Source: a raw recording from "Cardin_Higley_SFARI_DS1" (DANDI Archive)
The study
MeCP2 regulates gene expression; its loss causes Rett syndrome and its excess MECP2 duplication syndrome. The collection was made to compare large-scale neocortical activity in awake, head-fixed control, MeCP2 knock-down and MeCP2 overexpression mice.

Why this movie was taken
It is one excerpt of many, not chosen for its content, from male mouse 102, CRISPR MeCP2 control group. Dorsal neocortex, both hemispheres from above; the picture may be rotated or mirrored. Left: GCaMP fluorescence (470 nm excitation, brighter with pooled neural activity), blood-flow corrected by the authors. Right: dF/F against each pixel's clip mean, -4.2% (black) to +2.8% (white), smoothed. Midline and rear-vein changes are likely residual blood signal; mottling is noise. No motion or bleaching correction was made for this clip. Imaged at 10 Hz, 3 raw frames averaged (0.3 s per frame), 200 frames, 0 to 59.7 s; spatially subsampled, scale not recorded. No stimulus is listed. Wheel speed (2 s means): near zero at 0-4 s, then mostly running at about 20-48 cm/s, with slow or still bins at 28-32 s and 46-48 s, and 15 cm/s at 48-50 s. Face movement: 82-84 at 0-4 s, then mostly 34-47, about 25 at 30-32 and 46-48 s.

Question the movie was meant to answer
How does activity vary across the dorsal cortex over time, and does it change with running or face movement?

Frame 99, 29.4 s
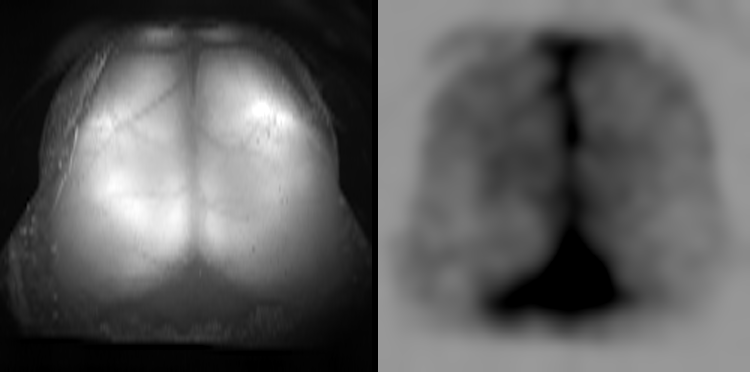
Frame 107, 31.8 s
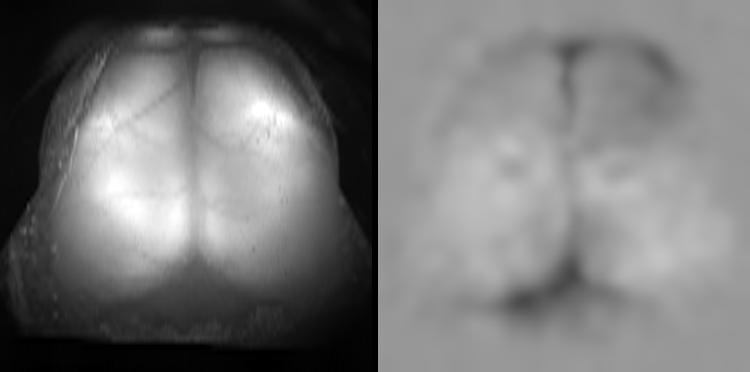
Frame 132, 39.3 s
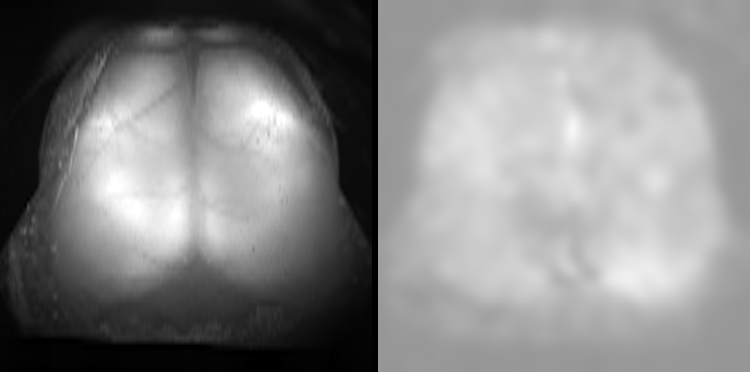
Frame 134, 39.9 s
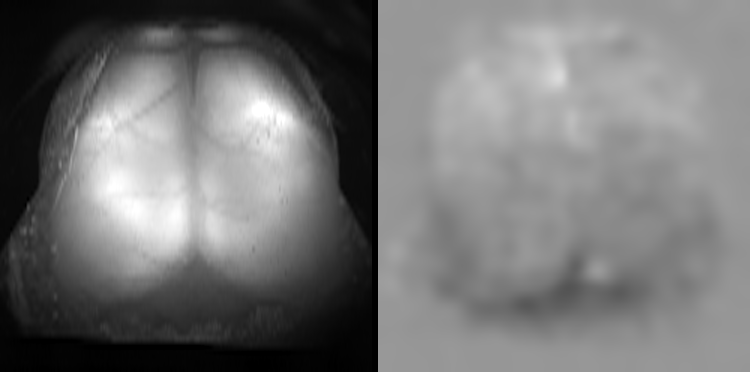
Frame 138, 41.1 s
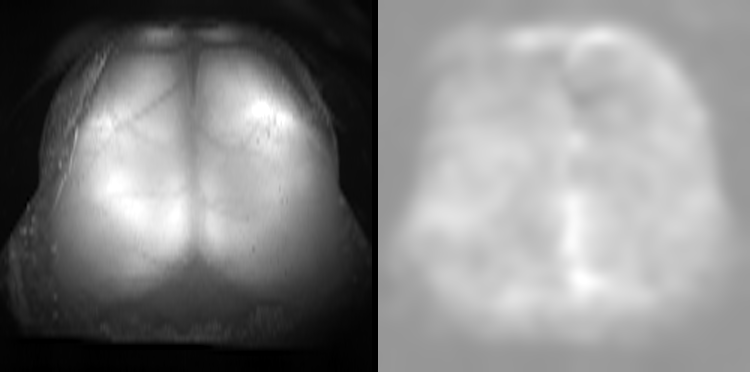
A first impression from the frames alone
Probable limb cortex is selectively silenced in every still period, in a compact bilateral pattern. Seen: paired medial patches are among the lowest tissue in the opening still bins. They stand out as discrete dark patches at 29.7-31.2 s and again at 47.1-48.3 s. They are not picked out in the running lows at 55.5 and 58.2 s, and at 10.8 s during running they stand out upward. Known: walking engages limb somatosensory and motor cortex. Inference: the deficit is lost motor drive or limb feedback on stopping. Its shape does not follow the veins, so it is a more specific behavioural signal than the global level, although medial blood may add to it.

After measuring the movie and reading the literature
Paired limb-region patches often dim extra on stopping
When head-fixed mice stop running, the calcium signal drops over most of the cortex, and in 5 of 7 stops it dropped further than neighbouring tissue predicted in two mirror-image patches where limb cortex is expected, but blood signal could still explain part of this.

When this mouse stops running, the calcium signal falls across the dorsal cortex, and two mirror patches beside the midline fall further. The tests that would prove a limb-cortex signal could not be run: there is no atlas registration, reflectance image, GFP-only control, passive limb movement or frame-rate wheel trace. One test also came out against "every still period": in whole 2 s bins the 30-32 s stop is no lower than 5 of 25 running bins.

What is seen is nevertheless real in the pixels. The patches are visible at 29.4-31.2 and 47.1-48.3 s, lie off the sinus, and their left and right contrasts correlate at 0.78. Predicted from anterior and posterior neighbours, with all running periods included, they are too low by 0.61, 0.38 and 0.64% at the three stops; 0, 2.6 and 0% of 152 running windows are as low. Adding unclipped vein signals does not remove this, although vein-only and lagged vein models shrink or reverse the absolute deficit.

"Selectively silenced" is wrong. Other tissue falls too, and running lows carry a proportional contrast. One of three stops is fully accounted for by that scaling; two are lower than it predicts.

Over four movies with sustained running and a full stop, the extra drop is clear in 5 of 7 stops: two of three here, two of two in rec_16170857 and one of one in rec_16170830, where it is striking by eye. The other movie with this subject id, rec_16170826, goes the opposite way. In rec_16170836, one of three running bouts brightens the patches beyond their neighbours. I withdraw an earlier argument that the patches form a special mirror pair, since many cortical points correlate with their mirror point as well.

The best reading, at about 60%, is that limb sensorimotor cortex has a larger share of a common running-related signal. Local blood signal is the main rival: large draining veins change with locomotion (PMC11931294), and a blood response of the patch tissue, or imperfect blood correction, would pass my vein controls. Face movement is a further rival and tracks the residual better than speed in three other movies, but here the patches are low at 0-4 s when the face is most active. Clip-mean scaling and smoothing alone would not make two separate patches.

The nearest opened paper already finds somatosensory nodes most activated in steady walking relative to rest (PMC10120783), though its spontaneous stops keep activation up. The dataset record reports no result. This is an expected signal with low novelty.

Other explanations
1. Residual blood signal (about 25% as main cause). For: sinus and confluence darken most at the same times; patch and sinus half-fall and half-rise within about 0.3 s; vein-only regression cuts the deficit to -0.48 and -0.20 and lagged veins reverse it to +0.28 and +0.37, though still below other tissue. Vein regressors cannot remove a blood response of the limb-area tissue itself. Against: compact off-vein shape; unclipped vein regression leaves it.
2. High gain only: the patch is a scaled copy of the common signal, nothing specific to stopping. For: running lows carry the same contrast in proportion (-0.26 at -1.30%, n=11 frames, vs -0.51 at -2.13%, n=25), and the 29.4 s stop is fully predicted by level. Against: 0-4 and 47-48.5 s are lower than predicted (-0.50 vs -0.20; -0.63 vs -0.24; residual SD 0.23), as are the rec_16170830 and rec_16170857 stops by the flank model. This rival is compatible with limb cortex being running-driven.
3. Face movement or arousal. For: face falls at 30 and 46 s; residual tracks face at least as well as speed in rec_16170830 (partial 0.59 vs 0.41), and in rec_16170826 (0.52 vs -0.35) and rec_16170836 (0.29 vs 0.01); neither is clear in rec_16170857. Against: at 0-4 s face is 82-84, wheel still, contrast low; one bout.
4. Processing: motion, repeats and clipping do not explain it. The clip-mean baseline makes a mostly running clip's stops look deep in all tissue, but cannot by itself place them in two patches. Smoothing could spread sinus darkening sideways, not make separate patches beside it. The authors' blood correction could create them if it over- or under-corrects locally; untested.

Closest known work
Nearest opened: PMC10120783 (passages): widefield GCaMP6f in head-fixed walking mice. Same: widespread increases with walking, largest in S1 nodes during steady walk relative to rest; authors remove vessel pixels because dual-wavelength correction may leave vessel-diameter artefacts during locomotion. Differs: averages over many bouts; in spontaneous stopping activation is maintained and anterior M2 rises, not a medial drop; no MeCP2 mice. Left as new: only the map-level description of an extra medial drop at single stops in fast-running mice, which follows from the S1 result.
PMC11931294 (opened at passages): draining veins near the sagittal sinus lose haemoglobin early in locomotion; fits the midline signal; no calcium or limb patches.
PMC10097678 (not opened; abstract opening): widefield map of forelimb proprioceptive cortex by passive displacement; no stopping.
Huo et al. 2014, PMC4131012 (not in the open collection; seen as a reference): likely relevant to limb-area blood responses in locomotion, not checked.

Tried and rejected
Motion, repeated frames and display clipping. The first running null, which left out 4-8 s, replaced by one that includes it. Mirror-seed maps as evidence of a special region, rejected by the seed-grid control. Vein-only and lagged vein models, unstable when extrapolated to stops. The all-frame global+vein residual weakens the speed relation here (r 0.28, shift p 0.07) and gives none in rec_16170826 (r -0.07). The simpler contrast vs speed also fails in rec_16170826 (r -0.56) and rec_16170830 (r 0.15, shift p 0.15), and holds in rec_16170857 (0.45) and rec_16170836 (0.82). ROIs in other movies were scaled by sinus and confluence position, not registered, so a misplaced box could hide or weaken the effect.

